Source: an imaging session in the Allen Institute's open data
# Same picture, different cells: gaze and drowsiness in the upper layers of mouse visual cortex

Two neurons in this mouse's visual cortex prefer the same photograph. As it flashes again and again, one answers and the other stays nearly quiet. Then the eye jumps slightly sideways, and within a second or two they have traded places. The picture has not changed. Half of the image-driven cells recorded here depended on eye position, some gaining and some losing, and part of what looked like noise in their responses was a faithful report of where the eye pointed.

The mouse also passed from hard running into a few minutes of apparent drowsiness and back. Its cortex was similarly active at both extremes, but partly different cells supplied the activity. And in the last seconds of the recording, after the stimuli had ended, a group of quiet cells switched on. The theme of the session is that few cells fire at any moment, and which ones do depends on much more than the picture.

## The circuit and the experiment

The primary visual cortex receives the retinal image by way of the thalamus. Excitatory pyramidal cells in its layer 2/3 combine input from layer 4, from each other and from other brain areas, and send the result to higher visual cortex. Each is sensitive to particular features in a small part of the visual field, its receptive field. Strong local inhibition keeps most of them quiet most of the time.

This Allen Institute session followed 551 such cells for 75 minutes, in one plane about 400 by 350 µm across and 175 µm deep. The animal was a four-month-old male, head-fixed on a running disc. It had been trained to lick for water when a flashed picture changed. On this day the spout was withdrawn and it simply watched eight photographs that it had seen in only one earlier session. A picture appeared for 250 ms every 750 ms and repeated until another replaced it. There were 356 such changes, and 198 flashes were omitted. Five minutes of grey screen came before and after the hour of flashes, followed by ten repeats of a 30-second film.

The cells made the slow calcium indicator GCaMP6s. A "transient" below means an abrupt rise in a cell's fluorescence of at least five times its noise, after subtracting the glow of the surrounding axons and dendrites, the neuropil. The typical one was a 27% rise that halved in 1.1 s. Transients probably mark bursts, because imaging at this scale misses most single spikes (Huang et al., 2021, eLife). All measurements come from this one mouse. Mechanisms are inferences, since nothing was manipulated.

## A handful of cells carries each picture

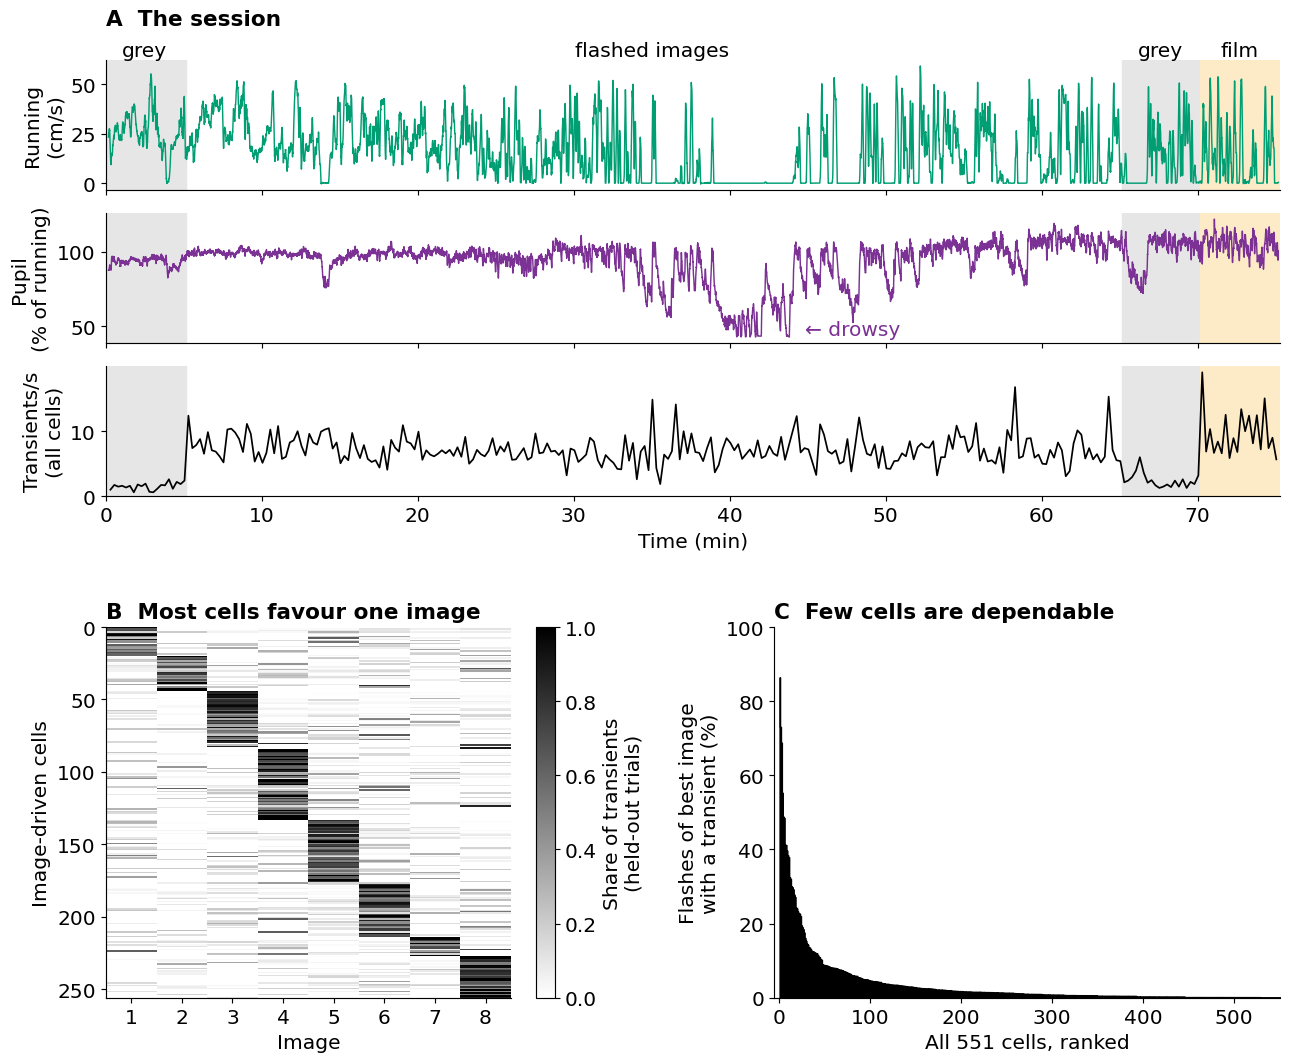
Responses began about 80 ms after a picture appeared. An average flash drew a transient from only 3.8 cells, or 0.7% of the population; stricter and looser thresholds gave 2.6 and 6.2. The median cell produced one transient every three minutes, and the busiest tenth of the cells produced 49% of the total. On the grey screen the mean rate fell from 0.78 to 0.21 per cell per minute (panel A), and 54% of cells gave none in ten minutes.

Over the hour, 256 cells (46%) proved to be image-driven, firing for some picture more than chance allows and on at least 1% of its flashes. They were very selective (panel B). In held-out trials, the median cell gave 68% of its transients to its favourite picture, against 12.5% for an indifferent cell. Each picture had between 12 and 51 such cells, scattered through the field. Neighbours shared a favourite no more often than distant cells did, about 14% of pairs in both cases.

Most were selective without being dependable (panel C). The median image-driven cell gave a transient on 3.5% of the flashes of its favourite. Only 47 cells exceeded 10%, and four exceeded 50%, or 77 and 15 allowing for responses hidden in the fading tail of the previous one. Yet transients alone identified the picture on 77% of held-out flashes, and the graded signals, small responses included, on 98%. Graded signals from eight well-chosen cells, one per picture, reached 94%.

This agrees with earlier work in which a few highly responsive cells sufficed to represent a natural image (Yoshida and Ohki, 2020, Nature Communications). The likely cause is a high effective threshold: a cell bursts only when the picture fits its receptive field well enough to overcome inhibition. Such a cell should be sensitive to small shifts of the picture.

## A small eye movement changes which cells answer

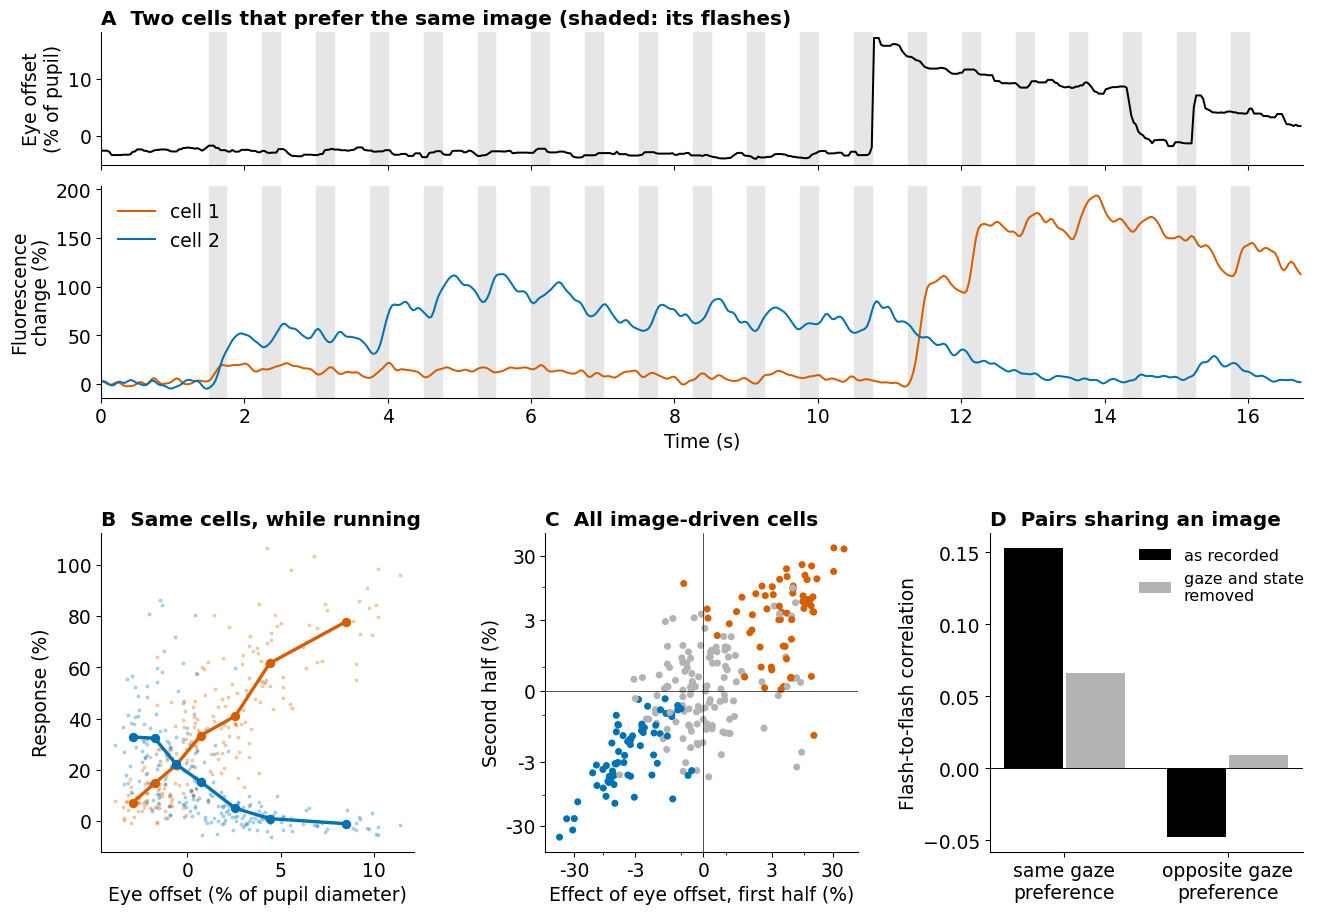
The eye made about eight quick horizontal jumps, or saccades, per minute. Of the large, cleanly isolated ones, 92% went in the same direction, after which the eye slid halfway back in about 2.5 s. A typical jump moved the pupil by 8 to 9% of its own diameter, probably a few degrees of gaze. The eye was clearly displaced during 22% of flashes. In head-fixed mice, saccades are known to accompany attempted head turns (Zahler et al., 2021, eLife).

Panels A and B show the pair of cells from the opening, chosen as a clear case. Across the 256 image-driven cells, 62 gave larger graded responses to their favourite picture when the eye was displaced and 67 gave smaller ones (orange and blue in panel C). Chance would give about five in all. Of the 47 most dependable cells, 31 were affected. These counts leave out flashes during or just after a saccade, and they allow for running, pupil size, sideways brain movement and elapsed time.

Gaze preferences were stable, with a rank correlation of 0.74 between the two halves of the hour (panel C). Cells that leaned towards the displaced position early on doubled their response there later. Those that leaned the other way lost 39%. Among the dependable cells, eye position predicted on average 9% of the flash-to-flash variance, about as much as running (10%) and more than pupil size (4%). In the most sensitive cell it predicted 61%. During running, the population's response to a single flash revealed eye position with a correlation of 0.82.

The simplest explanation is that the picture slides across the receptive fields, bringing an edge into register for one cell and out of register for another. Two observations fit this. The cells showed little matching dependence on gaze when the screen was grey, though they were then mostly silent. And of 25 cells that were gaze-sensitive for two pictures, seven preferred opposite eye positions for the two, which a fixed eye-position gain could not produce.

That may not be the whole story. The other 18 kept the same preference, and eye position could still be read, less well (0.55), from the patterns evoked by other pictures. The displaced eye also brought about 25% more transients overall. One guess is that the resting view has adapted its cells, so a less usual view finds fresher ones. A true eye-position signal could also contribute.

## Cells that vary together often share a gaze preference

Once the picture was accounted for, the cells fluctuated almost independently. The mean correlation between cells more than 25 µm apart was 0.01, and the strongest shared pattern held under 2% of the variance. These are low estimates, since subtracting the neuropil also removes any activity the cells truly share with it. Cells with the same favourite correlated at 0.05 while it was showing, and at 0.01 during other pictures.

Among the clearly gaze-sensitive cells, that modest average concealed two opposed camps (panel D above). With gaze preferences taken from the other half of the hour, pairs favouring the same eye position correlated at +0.15, and pairs favouring opposite positions at −0.05. Removing the effects of running, pupil, repetition and time left the gap intact, at +0.13 and −0.07. Removing eye position as well shrank it by about 70%, to +0.07 and +0.01.

Without the eye camera, these camps could have been mistaken for assemblies that excite their own members and inhibit their rivals. Most of the contrast between them is explained by eye position. The remainder might reflect synaptic connections, or eye movements too fine to measure.

## A few cells report the saccade itself

Saccades excited the circuit even when the screen was blank. In the half second after 41 saccades on grey, the population rate rose from 1.4 to 4.8 transients per second. Larger jolts of the brain without a saccade produced no rise (1.3 per second), so tissue movement is an unlikely cause. The mouse tended to speed up around saccades, but speeding up alone produced no rise either.

Four cells supplied more than half of these responses. The most faithful fired after 78% of saccades on grey. It also fired after 61% of 216 separate saccades during the pictures, compared with 1% of control moments shortly before them.

Visual cortex is known to receive a non-visual saccade signal from the pulvinar nucleus of the thalamus, and electrodes find responses to saccades on grey in about two thirds of its neurons (Miura and Scanziani, 2022, Nature). The few cells seen here may be those in which that input is strong enough to cause bursts. They could instead be responding to the edge of the screen sweeping across the retina.

## Running amplifies the response, and drowsiness dilutes it

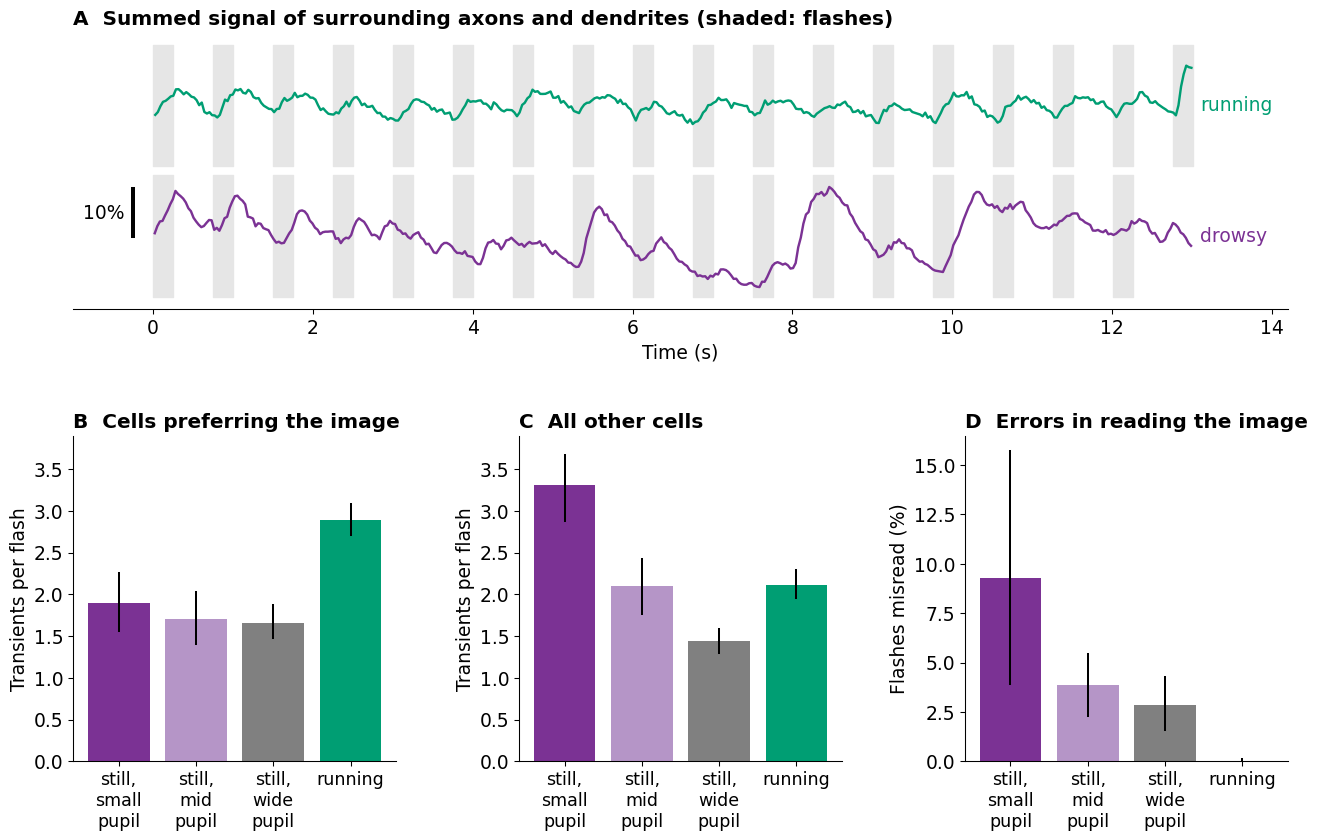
The mouse ran during 53% of flashes. It often paused with its pupil still wide, which separates the effect of running from that of pupil-linked arousal. For about four minutes in all, mostly near the fortieth minute, it sat still with the pupil at about 55% of its running diameter. I call this state drowsy, though no brain waves were recorded. The comparisons of firing below use flashes with the eye near its resting position.

Compared with wide-pupil stillness, running raised the transients of cells that preferred the current picture 1.7-fold (95% interval 1.5 to 2.0; panel B). Those of all other cells rose 1.5-fold (panel C). The pupil differed by only 3%, and the gain persisted within the middle half hour alone, so slow drift does not explain it. Running strengthened the responses of 104 image-driven cells and weakened 16. On the final grey screen it did little, with 1.9 transients per second against 1.7. Running therefore seems mainly to multiply visual drive.

Drowsiness acted differently. Cells that preferred the picture fired about as before (1.15-fold, interval 0.9 to 1.4), while all the others fired 2.3 times as often (1.9 to 2.6). This background activity was spread over 269 cells and had the size and slow decay of ordinary transients. The neuropil swung in large irregular waves, with about twice its alert variability (panel A). A minute of reduced pupil size on the grey screen also raised firing 2.4-fold, so the extra activity does not seem to need pictures.

Total activity was thus similar in the drowsy and the running mouse, at 5.2 and 5.0 transients per flash cycle, and lowest in alert stillness, at 3.1. But in held-out trials, cells preferring the picture supplied about half of the transients in either alert state and only 34% in drowsiness. The picture was misread from the population on one of 2,442 running flashes, on 3% of alert still flashes and on 9% of drowsy ones (panel D). Even the drowsy cortex kept most of its information about the picture.

Other work shows that pupil size tracks the activity of noradrenaline and acetylcholine axons in cortex (Reimer et al., 2016, Nature Communications), and that locomotion alters the interplay of pyramidal cells and inhibitory neurons (Dipoppa et al., 2018, Neuron). A plausible reading is that running raises the gain of the circuit, while the loss of these modulators releases slow collective waves that carry otherwise quiet cells over threshold. A smaller pupil and narrower eyelids also change the light reaching the retina, and that contribution cannot be excluded.

## A change of picture recruits more cells, even without reward

The first flash of a new picture recruited 8.1 cells, against 5.1 for late repeats, a 1.6-fold advantage. Counts in this section run higher than those above because they allow for the indicator's fading tail, which otherwise hides many answers to repeats. Among cells preferring that picture, the mean response was about 1.4 times as large. The advantage was nearly gone by the second flash, which recruited 5.4 cells. It appeared during both running and alert stillness (1.5-fold and 1.8-fold in cell count), so it needed neither licking, reward nor locomotion. It was smaller across the few drowsy changes, at 1.2-fold.

Cells differed in direction. In 79 image-driven cells the response fell with repetition, on average from an 18% rise in fluorescence to 10%. In 22 it grew, from 5% to 9%, building over several flashes, though that count depends heavily on how fast the indicator is taken to fade. Membership therefore shifts even within a run of identical pictures.

During an omitted flash only 1.4 cells gave a transient, against 1.0 on the grey screen, and just four cells fired significantly more during omissions than during flashes. After the gap, however, the same old picture evoked a response 1.3 times the usual size, close to that for a new picture. A little extra rest thus restored much of the response. This favours short-lived adaptation, such as synaptic depression, over a dedicated signal of surprise in these cells. The cell count recovered only partly (1.3-fold), which leaves room for a slower component. The cells that build up may be escaping from inhibition that itself adapts, but that is a guess.

## Many silent cells were waiting for another stimulus

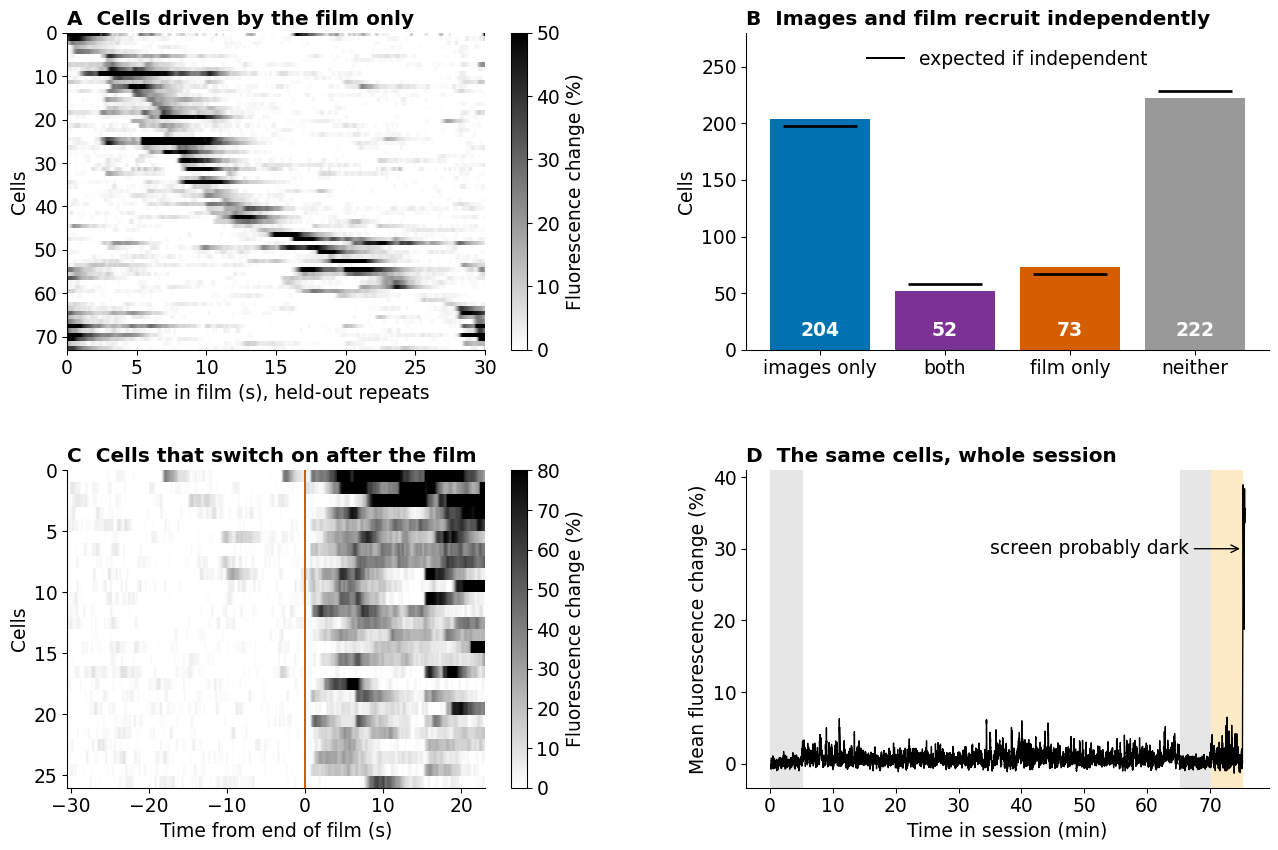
The film drove repeatable, time-locked transients in 125 cells (23%). Of these, 73 were not image-driven, and each had its own moments in the film (panel A). The 52 cells driven by both were close to the 58 expected if the two properties were independent (panel B). Answering the photographs thus said almost nothing about whether a cell would answer the film. This argues against one fixed class of responsive cells, at least among those active enough to be detected. That left 222 cells (40%) driven by neither.

The microscope ran for 23 s after the film ended. Within about four seconds the pupil widened by more than half, so the screen had probably gone dark. Twenty-six cells then held a higher mean fluorescence than in any equally long stretch of the session, a median of 22% above baseline (panels C and D). A typical stretch set such a record in one cell. Only the opening of the film did so in as many, and their rises were half as large. The remaining cells did not brighten on average. Seventeen of the 26 had been driven by neither pictures nor film, and the group's median cell had given only 12 transients in the hour of flashes.

These may be cells excited by darkness or held down by steady light, which a protocol at constant mean brightness would never reveal. This was a single unplanned event, however, with no record of the screen or of running, and a startle could have contributed.

The remaining 205 cells (37%) gave a median of nine transients during the hour. They need not be blind. Faint signals from the cells that were not image-driven still identified the picture on 82% of flashes. Those signals could be single spikes, but they could also be leakage from the neuropil, which alone reached 93%. Since each new kind of stimulus uncovered more cells, the likeliest reading is that many of the rest were never shown what they respond to.

## What the session suggests

In this patch of cortex, a picture makes a few dozen cells eligible to fire, and only a few of them burst on any one flash. Eye position and the last second or two of stimulation help to choose which. Running strengthens their response, and in drowsiness more unrelated cells join in. Picture identity survives all of this well. A higher area could read it from a few dependable cells, and from the changing membership around them it could also learn where the eye is pointing and whether the picture has just appeared.

